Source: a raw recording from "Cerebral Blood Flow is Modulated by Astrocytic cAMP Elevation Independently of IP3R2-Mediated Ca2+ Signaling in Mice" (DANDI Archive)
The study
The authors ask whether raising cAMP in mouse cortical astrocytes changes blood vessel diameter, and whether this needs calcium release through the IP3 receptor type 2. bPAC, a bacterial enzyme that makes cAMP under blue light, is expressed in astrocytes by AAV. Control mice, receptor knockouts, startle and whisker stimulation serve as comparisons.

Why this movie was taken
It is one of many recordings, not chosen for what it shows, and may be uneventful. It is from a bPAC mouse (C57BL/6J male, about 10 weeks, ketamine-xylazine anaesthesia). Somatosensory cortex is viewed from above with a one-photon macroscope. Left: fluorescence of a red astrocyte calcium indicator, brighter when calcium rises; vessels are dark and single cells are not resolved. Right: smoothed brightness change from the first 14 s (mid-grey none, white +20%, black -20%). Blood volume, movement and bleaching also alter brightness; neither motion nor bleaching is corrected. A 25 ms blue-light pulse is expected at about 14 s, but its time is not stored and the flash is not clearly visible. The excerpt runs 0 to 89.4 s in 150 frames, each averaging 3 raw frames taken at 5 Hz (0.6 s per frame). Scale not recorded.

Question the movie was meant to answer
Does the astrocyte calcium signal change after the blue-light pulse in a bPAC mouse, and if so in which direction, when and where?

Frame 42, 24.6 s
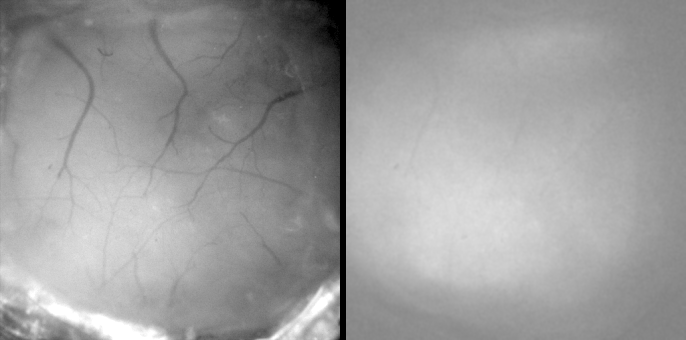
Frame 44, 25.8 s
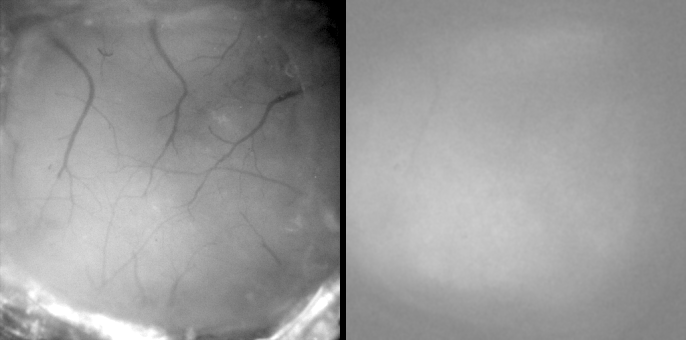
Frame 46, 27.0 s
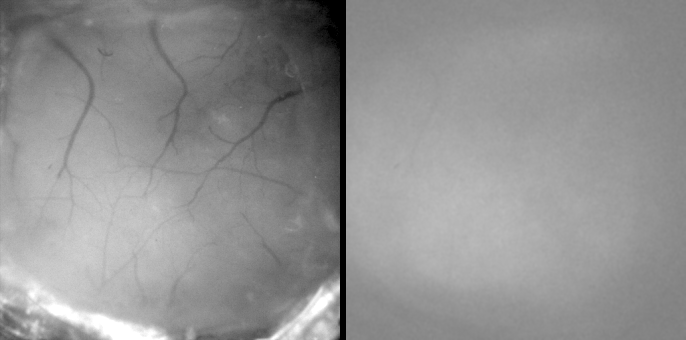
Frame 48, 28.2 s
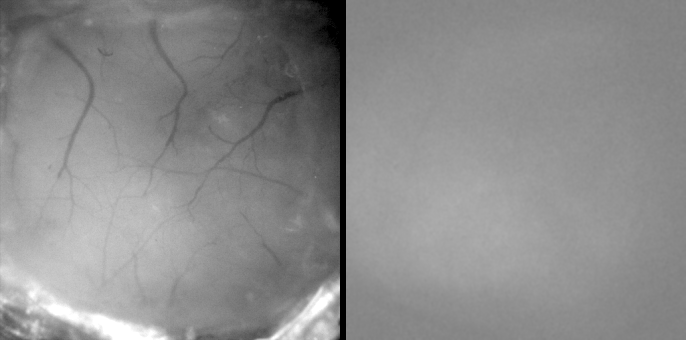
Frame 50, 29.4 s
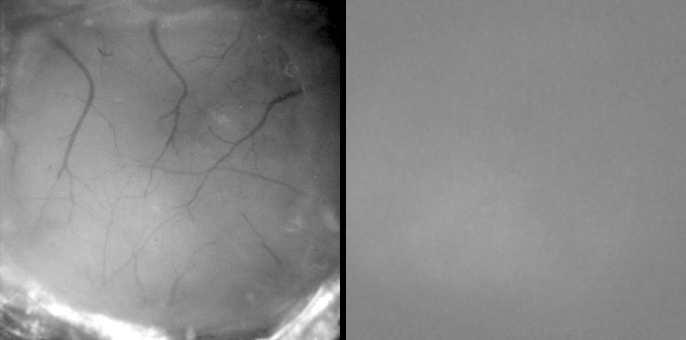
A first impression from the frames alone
The first-responding patch loses its contrast during recovery, then re-emerges as a separate slow residual. Seen: the patch that rose first is clearly highest at 18-20 s, is almost level with its flanks at about 25-27 s, and stands out again at 30.6-34.2 s with a similar broad-based outline that is still just visible at 35.4 s. The notes explain the late residual as a larger rise decaying at a similar rate. That alone does not easily make contrast vanish and return: after the flanks catch up, the core would have to decay more slowly than they do. Inference: the core may have two decay phases, a fast loss (store emptying or receptor inactivation) and a slow tail (store-operated entry, sustained cAMP action or slow mitochondrial calcium release). Alternatively, a broad absorption or baseline dip may be darkening the surround first. The second case would mean the calcium tail is partly hidden elsewhere.

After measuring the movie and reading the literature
First-responding patch never disappears; it fades slightly later
In this one recording, the brain patch that brightened first after the light pulse stayed brighter than the average of its surroundings until about 38 s, so it did not vanish and return; it did fade somewhat more slowly than they did, in both recordings of this mouse but not in every mouse, and why is untested.

The test that would settle the cause, a haemoglobin channel or a calcium-insensitive red fluorophore, cannot be run on these files. What follows concerns brightness.

A patch of the red astrocyte calcium signal brightens about 16 s into this bPAC recording and the rise spreads widely. The first reader saw the patch lose contrast at 25-27 s and return at 30-34 s, and proposed two-phase calcium decay.

Against its averaged surroundings the patch does not vanish and return. Core minus ring peaks at 7.1 points at 19.8 s and falls steadily: 3.3 at 24.6 s, 2.0 at 27.0 s, 1.2 at 30.6 s, 0.7 at 34.2 s, with no rebound in 4 of 4 bPAC movies. In this movie 0 of 84 core-flank pairs rebounded significantly, by a test that finds a 0.8-point dip where levelling would need about 2.2. The reader's refutation criterion is met for the averaged surround. The null is weaker in two other mice.

Some measurements favour the reader. The core/ring ratio does dip, to 1.31 at 25.8 s, even after offsets are removed. Against the left flank alone the difference is a flat shelf of about 0.5 points. In the same mouse's other recording, 5 of 80 pairs show a small significant rebound, at most 0.42 points or 4% of the peak difference. I infer that the eye followed the ratio and this shelf.

The late residual is real, though displaced from the initiating spot (overlap 0.31). The core decays more slowly than its flanks in 81 of 81 fits here and 81 of 81 in the same mouse's other movie; this is marginal in a second mouse (64 of 81) and reversed in a third (0 of 81). One exponential suffices for each region, so a fast loss followed by a slow tail is not supported. A merely delayed copy with drift misfits. The interpretation is therefore only partly supported: slower core recovery yes, two phases no.

The zero crossings, 34.8 and 33.0 s, depend on uncorrected drift: subtracting one control makes them equal. The undershoot mirrors the response map (r = -0.98), and haemodynamic occlusion is known to vary over cortex (PMC12119086), so uneven dimming may contribute. Averaging and smoothing could not create the slow shape.

The source paper was not readable; only its record was, and searches did not find it. The re-emergence should be retired as a relative-contrast effect. What remains is a small slow residual in one mouse, cause untested, of low interest.

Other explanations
1. Two decay phases in the core (first reader's idea). Test: one vs two exponentials, came out against it (dAIC +4); local core tau is about 8 s at 24 s and 5.2-5.9 s from 26.4 to 33.6 s, so it does not lengthen. A second phase hidden under the peak or offset is not excluded. About 5%. The reader's narrower deduction, that the core must decay more slowly than its flanks, holds in this mouse.
2. Surround dimmed first by absorption or an undershoot. Decisive test (haemoglobin channel or calcium-insensitive red fluorophore) cannot be run here. For: darkest region at 34 s is upper right; undershoot map mirrors the response (r = -0.98); controls dim by 1.1-2.0% in the same region at 36-42 s. Vessel contrast rises about 9% at 20-23 s and returns, ambiguous because unlabelled vessels look darker when tissue brightens. Against as the whole story: each region had its own offset and still differed in tau; but a different onset of dimming in core and flank is not modelled. As a contributor to the late residual: about 45%.
3. Same kinetics, a delay and drift only. Leaves a structured residual here, adequate in 028 (rms 0.094). About 10% for this movie.
4. Bigger responses last longer. Against: 021 has the largest response and shortest tau; block tau vs peak r = 0.15, 0.72, 0.12, -0.77.
5. Processing. Display scaling explains why a ratio looks like contrast; clipping touches about 1% of core pixels here, near the peak. Three-frame averaging (0.6 s) cannot make a 5 s feature; smoothing and widefield scatter mix core with ring, which can only shrink a difference between them; the excerpt includes baseline and plateau, but uncorrected bleaching shifts the zero level.

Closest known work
Nearest opened: PMC12119086 (selected passages): haemodynamic occlusion changes GFP fluorescence in widefield and two-photon imaging, comparable in size to sensor signals and uneven over cortex. Same: a regionally uneven non-calcium component is expected. Different: GFP, neurons, no cAMP. Left as new at most: an early bPAC patch that recovers more slowly in one mouse.
PMC5660282 (abstract only): spatial and temporal heterogeneity of ATP-evoked astrocyte calcium in cortical slices. Different: slice, ATP.
PMC10487464 (opened, passages): macroscope and blue LED over thinned skull; control arterioles also dilated after 3 s of light, so a vascular part should not be dismissed. Different: Gq opsin, labelled plasma.
PMC6981284 (opened, passages): cortical astrocyte calcium and cAMP in vivo; no core-flank recovery in passages read.
PMC13355343 (opened, passages): calcium-cAMP crosstalk in olfactory bulb astrocytes; mostly calcium driving cAMP.
PMC12440239 (opened, passages): ChR2-evoked astrocyte calcium; nothing matching in passages read.
In what I read, none reports a patch losing and regaining contrast.

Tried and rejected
Vessel contrast as haemodynamic proxy: worked in the main movie and 028, non-finite in 018 and 021, ambiguous where it worked. Left panel of 018 and 021 saturates in the core, so the right panel was used, itself clipped at the peak. First rebound sweep flagged 018 and 021; the largest hits sat at 20.4-21.6 s during clipping, so I re-ran it at 22-37 s: 021 became 0/61, but 5/80 remained in 018, which counts against an absolute 'no rebound anywhere' for this mouse. In a check the injected-dip control failed up to 1.0 in 028 and 2.0 in 021, mended only partly by the later window. My first explanation of the rising ratio as the ring merely nearing zero was dropped: the offset-removed ratio dips too. Exponential fit errors ignore autocorrelation.

